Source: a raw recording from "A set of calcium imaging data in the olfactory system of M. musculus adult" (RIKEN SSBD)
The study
In vivo two-photon GCaMP imaging of olfactory sensory neurons, their axon terminals in bulb glomeruli, and mitral/tufted cells. The collection compares activity during nasal airflow (natural breathing, artificial sniffing or continuous flow) and during odors at several dilutions.

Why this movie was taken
One trial of a guaiacol/acetophenone series under periodic or continuous airflow; it was not chosen for what it shows. Here: guaiacol 1:1000 with periodic airflow, one artificial sniff per 0.6 s (both inferred from file labels; the sniff period also from the series' signals). The structures are taken to be mitral/tufted dendrites in glomeruli (inferred). GCaMP variant and genotype are not recorded. Both panels show the same 509 x 24 µm strip, 0.66 µm per pixel, enlarged 3x. Top: fluorescence in gray. Bottom: dF/F against the 47-52 s mean, blurred 4 µm: black no change, red +30%, yellow +80%, white +150% or more, blue -25%, cyan -50%. 207 frames, 0.106 s apart, each the mean of 3 scans (about 5-6 frames per sniff), cover 47.0-68.8 s of a 76 s recording. Odor onset is not recorded; about 54 s is inferred from other signals in the series; odor end is unknown. No motion or bleaching correction; detector offset not subtracted.

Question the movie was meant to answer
Does fluorescence in this strip change with sniff pulses or odor, and if so where, when and in which direction?

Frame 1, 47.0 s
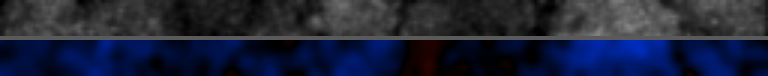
Mitral and tufted cells, the output neurons of the olfactory bulb, probably supply most of the GCaMP signal in this strip, through apical dendrites that branch inside glomeruli. The patchy brighter domains, tens of micrometres wide and separated by dimmer gaps, fit several neighbouring glomeruli, although one thin strip cannot fix their borders. In each glomerulus, axons of sensory neurons sharing one odorant receptor release glutamate onto these tufts; the tufts depolarise, calcium enters and GCaMP brightens. Periglomerular and short-axon cells can inhibit the same circuit. In other work, airflow alone can drive it, because sensory neurons respond to mechanical pressure as well as odorants. The trial asks how guaiacol changes activity already paced by a sniff every 0.6 s.

Odor has probably not arrived, so this is the airflow-only state. Calcium in most tufts sits below its own 47–52 s average, most clearly in the brightest domain, while a narrow dim zone is slightly above. A dip shared by several domains would fit a trough between sniff-driven calcium rises, but one frame cannot separate that from slow drift or tissue movement. If sniffing paces it, the signal should recover and dip again every five to six frames.

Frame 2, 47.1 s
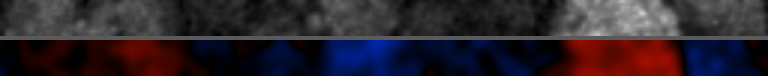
Calcium has jumped in one glomerulus while its neighbours stay low. Within about 0.1 s, the mitral and tufted dendrites of the brightest domain, about 80 µm across, go from about 12% below their average to roughly 16% above it. The rise fills the domain and stops sharply at its edge, with the adjoining tissue still below average. A second region, near the opposite end of the strip, rises more weakly, to at most about 10%, while the domain between them sinks to about 10% below.

This selectivity argues against a brightness change shared by the whole strip, and slow drift could not reverse so fast; tissue movement is less likely but not excluded. Probably a sniff has just driven a synchronous volley from this glomerulus's sensory axons, depolarising many dendrites together. The silent neighbours may receive weaker or later input, or more inhibition. The slight elevation in the narrow dim zone has gone; at about 3% it could be noise, or tissue that is active late in the sniff. Sniff locking still needs a repeat after about 0.6 s.

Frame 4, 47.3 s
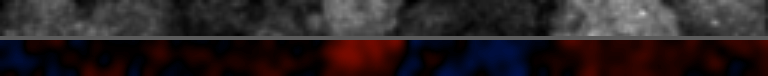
The glomeruli are taking turns. The brightest glomerulus holds its calcium high, about 20% up, for about another 0.1 s, then falls to roughly 5% above its average. Meanwhile, the mid-strip glomerulus, about 50 µm wide, climbs from about 10% below its average, through it, to about 10% above. So this neighbour was late rather than silent, by 0.1-0.2 s, or roughly a quarter of a sniff. The weaker region at the opposite end fades with the early one, and the dim tissue between the two main glomeruli stays slightly low.

Opposite changes in separate domains weaken the case for a shared brightness artifact. Staggered sniff phases fit better: in other work, mitral and tufted cells are diverse in their latency and time to peak after an inhalation of odor [PMC6597857]. The late glomerulus may get slower sensory input or be held back first by periglomerular inhibition. The early one's fall probably reflects input ending and calcium being cleared, though so quick a drop leaves tissue movement possible. No repeat has been seen yet.

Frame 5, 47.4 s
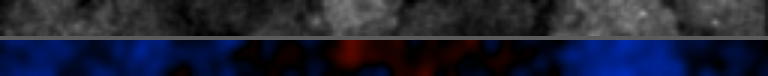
The early glomerulus's calcium transient has collapsed, and the late one is following it down. Within 0.1 s, dendrites of the brightest glomerulus drop from about 5% above their average to about 13% below, near their level at 47.0 s, and the weaker region at the opposite end falls with them, to about 10% below. The mid-strip glomerulus also declines, from about 11% to 4% above average, and stays up mainly along one side, so the lag seen on the way up persists on the way down.

Sensory drive has probably ended in the early glomerulus, letting pumps and buffers clear calcium; periglomerular inhibition may hasten this. The drop is fast for GCaMP, whose decay often takes a few tenths of a second, so a small focus shift in step with the sniff could contribute. The tissue between the two main glomeruli edges up from slightly low, which a uniform dimming would not produce, but the change is near noise. Sniff pacing predicts the early glomerulus will rise again near 47.7 s.

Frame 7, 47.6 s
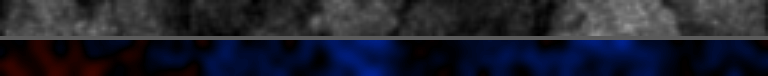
A new cycle appears to be starting before the late glomerulus has finished the old one. Dendrites of the brightest glomerulus first sink further, to about 23% below their average, then recover within about 0.1 s to roughly 6% below. The weak region at the opposite end turns with them, from about 10-13% below average to average or slightly above. Meanwhile the mid-strip glomerulus keeps falling, to about 9% below, so the two groups again move in opposite directions.

The upturn is on course for the rise predicted near 47.7 s, about one sniff after the first. Probably fresh airflow is driving the early glomerulus's sensory axons, while calcium is still being cleared in the late one. Shared dimming cannot explain the opposed changes, but sniff-locked tissue movement still could. The next test is whether the late glomerulus rises 0.1-0.2 s after the early one.

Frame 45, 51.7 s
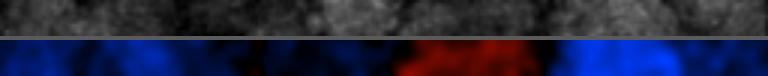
Airflow alone is still pacing this patch of bulb, and the glomeruli keep the same order about seven sniffs later. Within the latest cycle, dendrites of the brightest glomerulus rose from about 22% below their average to about 13% above, then fell back to 21% below, on a rhythm that averages 0.6 s. The opposite end rose and fell with them. The mid-strip glomerulus again lagged, by about 0.14 s on average, peaking only about 4% up in this cycle against 10-14% in earlier ones. This supplies the repeat the earlier notes lacked. In a continuous-airflow trial of the same strip this rhythm almost vanishes, at about 1% instead of 20% in the brightest glomerulus, so the airflow pulses drive it rather than the heartbeat or spontaneous breathing.

The dim tissue between the two main glomeruli, about 90 µm wide, rises when the brightest is at its trough. Its usual swing is only about 3%, some 0.27 s behind the brightest, but it recurs each sniff, so it is not noise; the 11% rise at 51.7 s is unusually large. It may be another, later glomerulus, delayed by slow sensory input or early inhibition. Domain borders shift by only a fraction of a micrometre, which argues against sideways movement, but focus shifts driven by the airflow pulses could also repeat this pattern.

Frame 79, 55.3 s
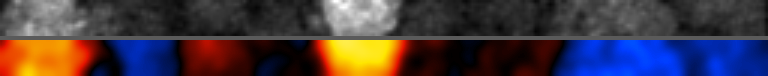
Guaiacol has probably reached the nose, and three glomeruli now respond far above their airflow rhythm. The mid-strip glomerulus starts first, already about 33% up at 54.63 s while the opposite end is still below average. One frame later all three are high, and by 54.84-54.95 s the mid-strip tuft is near the 150% ceiling of the scale. The opposite end, which swung as one under airflow, now splits: its outer glomerulus reaches about 110%, while the domain beside it, about 45 µm wide, peaks near 20% and drops back to 14% below. A previously inconspicuous domain, about 40 µm wide, also reaches about 110%. Probably the sensory neurons of the three bind guaiacol, adding odor drive to each sniff. The mid-strip tuft is still about 78% up at the cycle's end, so the next sniff will start before its calcium is cleared. Its airflow lag has become a lead at onset, perhaps because stronger input crosses threshold sooner.

The brightest glomerulus instead loses its airflow peak, reaching only its average before falling to 23% below, within its usual trough range. The tissue beyond it, on the side away from the mid-strip, sinks to 17% below, more than twice its airflow trough. Lateral inhibition through periglomerular or short-axon cells could cause both, as could weaker sensory input. In other work, strong lateral inhibition comes from only a few scattered glomeruli rather than all neighbours [PMC6367436], which would suit such selective losses. Such large changes within stable borders make tissue movement an unlikely cause of the new responses.

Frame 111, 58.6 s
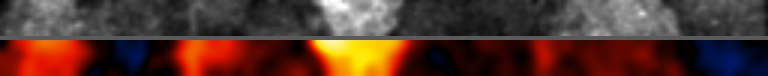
Guaiacol drive is probably still present, but the strongly driven glomeruli now largely reset between sniffs. The mid-strip tuft peaks at roughly 95% above average, down from about 145%, and most of it falls to about 10%, so calcium no longer carries over into the next sniff. The outer opposite-end tuft has also shrunk, from about 110% to 67%. Receptor adaptation, depression at sensory terminals or stronger inhibition could each reduce the drive and let clearance catch up. The opposite-end tuft now leads the mid-strip one, by about 0.1 s.

The brightest glomerulus swings only from about 8% below to 11% above average, roughly half its airflow range. It peaks about 0.2 s after the opposite end in every sniff from 55.3 s on, whereas under airflow alone they rose within about 0.05 s of each other, probably because inhibition early in the sniff delays its firing. The 45-µm domain beside the opposite-end tuft keeps its timing but is pressed down, peaking near 3% and falling to 16% below, so suppression need not bring delay.

One corner of the mid-strip tuft and a thin process beside the 40-µm domain also pulse with each sniff but fall less far than the tissue beside them, to about 30% and 10% above average. The same two spots do so in a second guaiacol trial, so they are probably dendrites or juxtaglomerular cells with slower or more sustained calcium, rather than chance movement.

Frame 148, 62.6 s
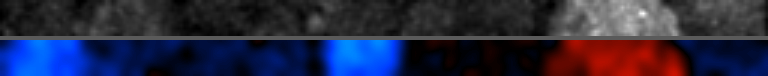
The glomeruli that guaiacol excited most are now silenced, while their suppressed neighbours have rebounded. The last mid-strip pulse came at about 60.4 s, and by 60.9 s the tuft was below its airflow average. It and the outer opposite-end tuft now sit about 26-32% down throughout the sniff, well below the mid-strip tuft's airflow troughs, with almost no sniff rise. Their baseline activity has probably been lost too. The brightest glomerulus jumped to about 30% above average at 60.9-61.0 s and now swings between about 11% and 31%, a smaller swing on a raised base, again in step with airflow.

Sniff drive itself persists: the 45-µm domain beside the opposite-end tuft, held down during the odor, swings from about 12% below to 15% above average. These opposed changes argue against bleaching.

Odor has probably ended, at about 60.7 s. Sensory neurons desensitised by guaiacol may no longer answer airflow, or their terminals may be depressed. In other work, habituation of glomeruli by a longer, 30 s odor was traced mainly to the sensory neurons [PMC4585128]. Inhibition or spike afterhyperpolarisation could also hold the tufts down. The brightest glomerulus may be rebounding as lateral inhibition lifts. Still-present odor with deep adaptation would look similar.

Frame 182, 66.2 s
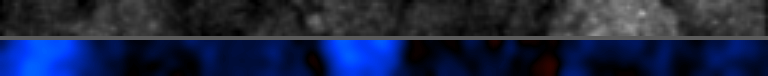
The airflow rhythm is returning around the two silenced glomeruli. The brightest glomerulus has lost its raised base and swings about its average again, from about 12% below to 12% above, somewhat less than its pre-odor range. The dim zone beside it still rises last, about 0.2 s later and by only 6%, much as before the odor. The 45-µm domain beside the opposite-end tuft rises to about 19%, rather more than its pre-odor peaks of about 12%. Probably lateral inhibition and the rebound after it have both largely faded, which strengthens the case that guaiacol has gone.

The outer opposite-end tuft stays about 25-29% below average with almost no sniff rise. The mid-strip tuft shows a first hint of recovery: within the sniff it lifts from about 28% to 15% below average, peaking about 0.1 s after the 45-µm domain, close to its old airflow lag, then sinks back to 25% below.

Because neighbours answer the same airflow, the lasting silence probably belongs to the glomeruli guaiacol drove hardest. Persistence over several seconds fits desensitised sensory neurons or depressed terminals better than brief afterhyperpolarisation, but prolonged local inhibition remains possible.

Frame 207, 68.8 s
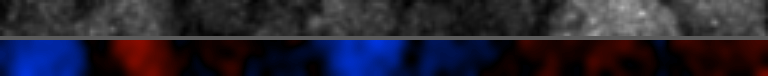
The two silenced glomeruli continue to recover, and the rest of the patch is back on its airflow rhythm. The outer opposite-end tuft now swings from about 24-27% to about 13% below average within the sniff, rising together with the 45-µm domain beside it. Some of that swing could be the neighbour's out-of-focus light. The mid-strip tuft has lifted to about 16-21% below average, with little clear sniff rise.

Partial refilling of both tufts argues against bleaching, which would not reverse, and fits slow recovery of desensitised sensory neurons or depressed terminals. Fading local inhibition would look similar.

The brightest glomerulus falls from about 11% above to 20% below average and climbs again, in step with the 45-µm domain. The dim zone peaks near 6% in its trough, as it did under airflow before the odor. So the staggered sniff order survives guaiacol, but the strengths of the glomeruli guaiacol excited do not fully return by the movie's end.

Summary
Sensory axons sharing one receptor converge on a glomerulus, where glutamate drives mitral and tufted dendrites and local interneurons restrain them. This strip probably crosses several glomeruli. From 47 to about 54.5 s, airflow paced them every 0.6 s in a staggered order: the brightest and opposite-end glomeruli first, the mid-strip about 0.14 s later, and, very weakly, the dim zone near the brightest one's trough. At about 54.6 s, probably with guaiacol, the mid-strip tuft jumped toward 150% above average and stayed high for about 1 s. It gave about ten sniff-locked pulses in all until about 60.6 s, the first two merged, its troughs deepening toward baseline. The outer opposite-end and 40-µm domains were also excited. The brightest lost its airflow peaks and later fired late in the sniff, while a 45-µm domain beside the opposite-end tuft and the tissue beyond the brightest were suppressed. By about 61 s the mid-strip tuft had dropped below baseline and the brightest and 45-µm domains had rebounded. At 62.6 s the mid-strip and outer opposite-end tufts were about 30% down. Airflow rhythm had largely returned elsewhere by 66.2 s, but these two had only partly recovered by 68.8 s.

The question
Yes, fluorescence changes with both. The movie answers clearly where and in which direction, but only partly why. Sniff-period swings recur throughout 47-54 s, about ±20% in the brightest glomerulus, ±12% in the 45-µm domain, ±10% or less elsewhere, at different phases. In a continuous-airflow trial of the same strip they fall to about 1%, so the pulses drive them. A much larger rise starts at 54.6 s in the mid-strip, outer opposite-end and 40-µm domains, while the brightest, the 45-µm domain and the tissue beyond the brightest lose activity. After about 60.7 s the signs reverse in the main excited and suppressed glomeruli. A second guaiacol trial repeats all of this. Attribution to guaiacol still rests on inferred timing, without a blank odor trial. Sideways movement is well under a micrometre, but focus shifts driven by airflow could contribute to the small swings, and unsubtracted offset makes the percentages underestimates.

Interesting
1. The two most strongly excited glomeruli stay below baseline for about 8 s, though neighbours still follow airflow; the second guaiacol trial shows the same. Desensitised sensory neurons, depressed terminals or prolonged inhibition could explain this. In a continuous-airflow acetophenone trial, with almost no sniff rhythm to lose, several odor-driven glomeruli also fall about 25-35% below baseline afterwards, so tonic activity is lost as well as the airflow response. The effect is clear; its cause is not. Imaging glutamate and axon calcium, then blocking GABA-B receptors, would help separate these.

2. The mid-strip tuft's troughs deepen over roughly 3 s while its peaks settle from about 145% to 93-95%; the outer opposite-end tuft's peaks keep shrinking, from about 110% to below 60%. Inhibition or adaptation may be restoring separate sniff signals after an initial overload, at different rates in different glomeruli. I am confident of the pattern, which repeats in the second trial, less of the mechanism, and GCaMP nonlinearity may contribute. Repeated trials with continuous flow and silenced short-axon cells would test it.

3. The brightest glomerulus, within about 0.05 s of the opposite end under airflow, lags it by 0.20-0.27 s in each of nine odor sniffs, and returns to step after odor. The suppressed 45-µm domain keeps its timing. Lateral inhibition may delay firing in one glomerulus and only weaken it in another, so timing could carry odor information. Confidence in the lag is fairly high, since a second trial also shows it; confidence in inhibition as the cause is low. Faster imaging across dilutions, with interneurons silenced, would test this.

